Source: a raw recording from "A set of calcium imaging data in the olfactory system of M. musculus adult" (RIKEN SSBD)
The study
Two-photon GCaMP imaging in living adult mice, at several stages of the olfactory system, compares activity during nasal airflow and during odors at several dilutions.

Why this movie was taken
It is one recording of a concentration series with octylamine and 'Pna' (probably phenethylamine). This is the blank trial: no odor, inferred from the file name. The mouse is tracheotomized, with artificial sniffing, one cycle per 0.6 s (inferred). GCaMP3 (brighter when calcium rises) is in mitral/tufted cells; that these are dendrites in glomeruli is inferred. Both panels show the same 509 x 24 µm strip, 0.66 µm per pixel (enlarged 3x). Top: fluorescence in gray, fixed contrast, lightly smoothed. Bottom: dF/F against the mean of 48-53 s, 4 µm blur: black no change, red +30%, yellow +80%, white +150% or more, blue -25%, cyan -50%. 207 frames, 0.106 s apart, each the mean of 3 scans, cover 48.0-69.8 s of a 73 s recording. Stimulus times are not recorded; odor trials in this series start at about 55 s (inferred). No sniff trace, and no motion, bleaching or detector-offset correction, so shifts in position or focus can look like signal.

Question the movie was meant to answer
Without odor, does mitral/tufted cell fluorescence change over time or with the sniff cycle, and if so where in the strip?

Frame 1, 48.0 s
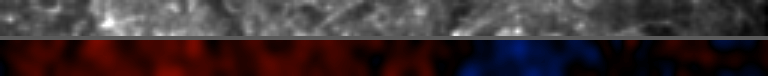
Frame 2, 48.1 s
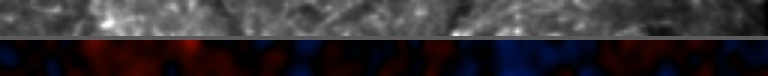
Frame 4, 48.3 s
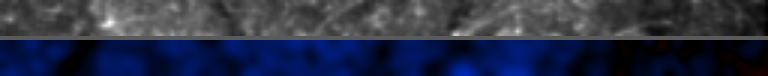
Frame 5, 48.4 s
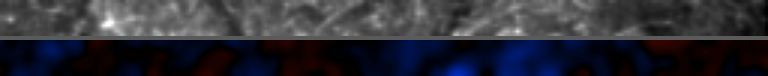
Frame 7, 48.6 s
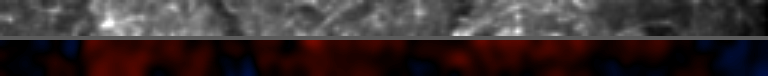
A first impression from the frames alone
Clean-air sniffing drives a 0.6 s calcium rhythm with a stretch-specific phase; the outermost far end leads by about 0.13 s. The frames and kymograph show a repeating rise and fall of GCaMP3 throughout a blank trial. My earlier averages put the middle about 0.03-0.04 s ahead of the brightest-punctum neuropil, the stretch beyond it about 0.02 s behind, and the outermost far end about 0.13 s ahead. The order is not a one-way sweep along the strip, and it recurs before odor in the four odor trials checked. From other work, airflow alone can drive sensory neurons. Inference: each glomerulus has its own airflow phase, so a baseline time code exists before any odor. Only the far-end lead exceeds one frame; the smaller lags rest on averaging.

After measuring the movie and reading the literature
Odor-free sniffs pulse the bulb, unequally timed
With no odor given, each artificial sniff makes fluorescence rise and fall along this strip of one mouse's olfactory bulb, nearly together almost everywhere but about 0.13 s earlier in one dim patch at the far end, in all five movies examined; such sniff-locked timing differences are already known.

Air moving through the nose can excite olfactory sensory neurons without odor, and mitral/tufted cells follow. The first reader saw such a rhythm in a blank trial and claimed a separate phase for each stretch, the far end leading by 0.13 s.

What cannot be tested comes first. There is no calcium-insensitive label, sniff trace, no-flow trial or second mouse, so the cause of the rhythm and a focus contribution remain open. The test for steps at glomerular borders came out against: boundaries picked automatically from brightness dips did no better than random ones, although hand-placed ones had looked good.

The rhythm is real: one sharp peak at 1.67 Hz in 5 of 5 movies, with half-amplitudes of 3-12% in the blank. The far end leads the neuropil around the brightest punctum by 132 ms in the blank (95% interval 122-140) and by 100-151 ms before odor in 4 of 4 other trials. It holds in every quarter of the blank and in both halves of the patch, and injected leads are recovered correctly. The middle leads by about 15 ms and the next stretch lags by about 21 ms, with the same sign in 5 of 5 movies, but each exceeds single-trial error in only 2 of 5. The strip is thus largely synchronous, with one early patch.

Averaging three scans per frame and the missing offset correction change amplitudes, not a 130 ms lead; a strip scan lasts about 35 ms. In-plane motion is at most 0.14 um, and correcting it leaves 90-147 ms. Sharpness does vary with the sniff. Its phase follows each region's own brightness, and fine structures pulse at the regional phase (144 ms early at the far end in the blank). This favors calcium in labelled structures over a shared focus change, but local focus change is not excluded.

Best reading: sniff-locked calcium whose timing differs between at least two places (about 70%). Glomerular identity, mechanical drive and a timing code are inferred. Residual odor is possible: the odor-sensitive near end rises 12% in the blank when odor would arrive.

None of this is new in kind. The dataset was made to compare airflow with odor; its probable source, Iwata and colleagues 2017, is titled 'Mechanosensory-based phase coding of odor identity in the olfactory bulb' (reference), but I could not open it. The nearest paper I opened, PMC7378796, reports odor-free sniff-locking in most sensory glomeruli with distributed phases, and different phases for mitral and tufted cells. What remains is one strip's layout, in one mouse.

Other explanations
1. Local sniff-locked focus or pressure movement mixed with calcium. Sharpness is modulated at the sniff rate (blank far end 5.8%; an injected modulated blur gives 10.9% there), so this stays open. Against: sharpness phases differ by region and follow local brightness; in-plane motion is tiny. About 17% as main cause of the far-end lead.
2. Cell type or depth: mitral and tufted cells peak at different phases without odor (PMC7378796). Compatible with real calcium; about 20%. Not testable.
3. Residual or contaminating odor rather than mechanical drive. For: the near end, strongly odor-responsive (up to 3.2-fold), rises 12% in the blank when odor would arrive. Not testable here; about 25%. Concerns cause, not timing.
4. Smooth gradient or mixing rather than glomerular steps. Automatic boundaries do not favor steps; open, especially for the small lags.
5. Different calcium duration. Possible for lags under 30 ms; at the far end rise and fall both come early in the blank.
6. Scan time: about 35 ms per strip (from 28 Hz; inference), too short for 130 ms. Rejected for the far end, not for lags under 35 ms; those are averages over all lines, so a bias is unlikely.
7. Noise or sampling. Rejected for the far end (5 of 5; injection).

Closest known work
PMC7378796 (opened), the nearest paper opened. Same: odor-free sniff-locked GCaMP in mouse bulb, in most OSN glomeruli (90-100% in anesthetized mice), with a distribution of preferred phases, and mitral and tufted cells at different phases. Differs: natural breathing, GCaMP6f, OSN terminals and somata rather than presumed mitral/tufted dendrites under artificial sniffing. Left as new: only this strip's layout.
Iwata et al. 2017, Neuron (no PMC copy found, not opened): by title and citations closest and probably the source.
PMC8059884 (opened): glomerulus-specific inhalation-linked latencies of glutamate onto mitral/tufted dendrites, mainly with odors.
PMC3432043 (opened): respiration-linked membrane oscillations in rat mitral/tufted cells without odor; no imaging of glomeruli.
PMC8007577 (opened; abstract): respiration-locked bulb field potentials, ascribed mainly to OSN sensitivity to air pressure.

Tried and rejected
Claim of steps at glomerular borders: favored with hand-placed boundaries, not upheld with automatic ones; withdrawn. Even in a check the advantage within x<224 was slight (leave-one-movie-out error 316 against 320). A failed registration call (12) was replaced by a gradient fit (13, 14). A focus proxy with an injected positive control found sniff-rate sharpness modulation; phase analysis favors pulsing structures but does not exclude focus. Phase shifts during odor are too weak and drift-prone to use, so odor-dependent timing is not offered as evidence. The dim-stretch lag varies and is not claimed. Searches for the source failed.

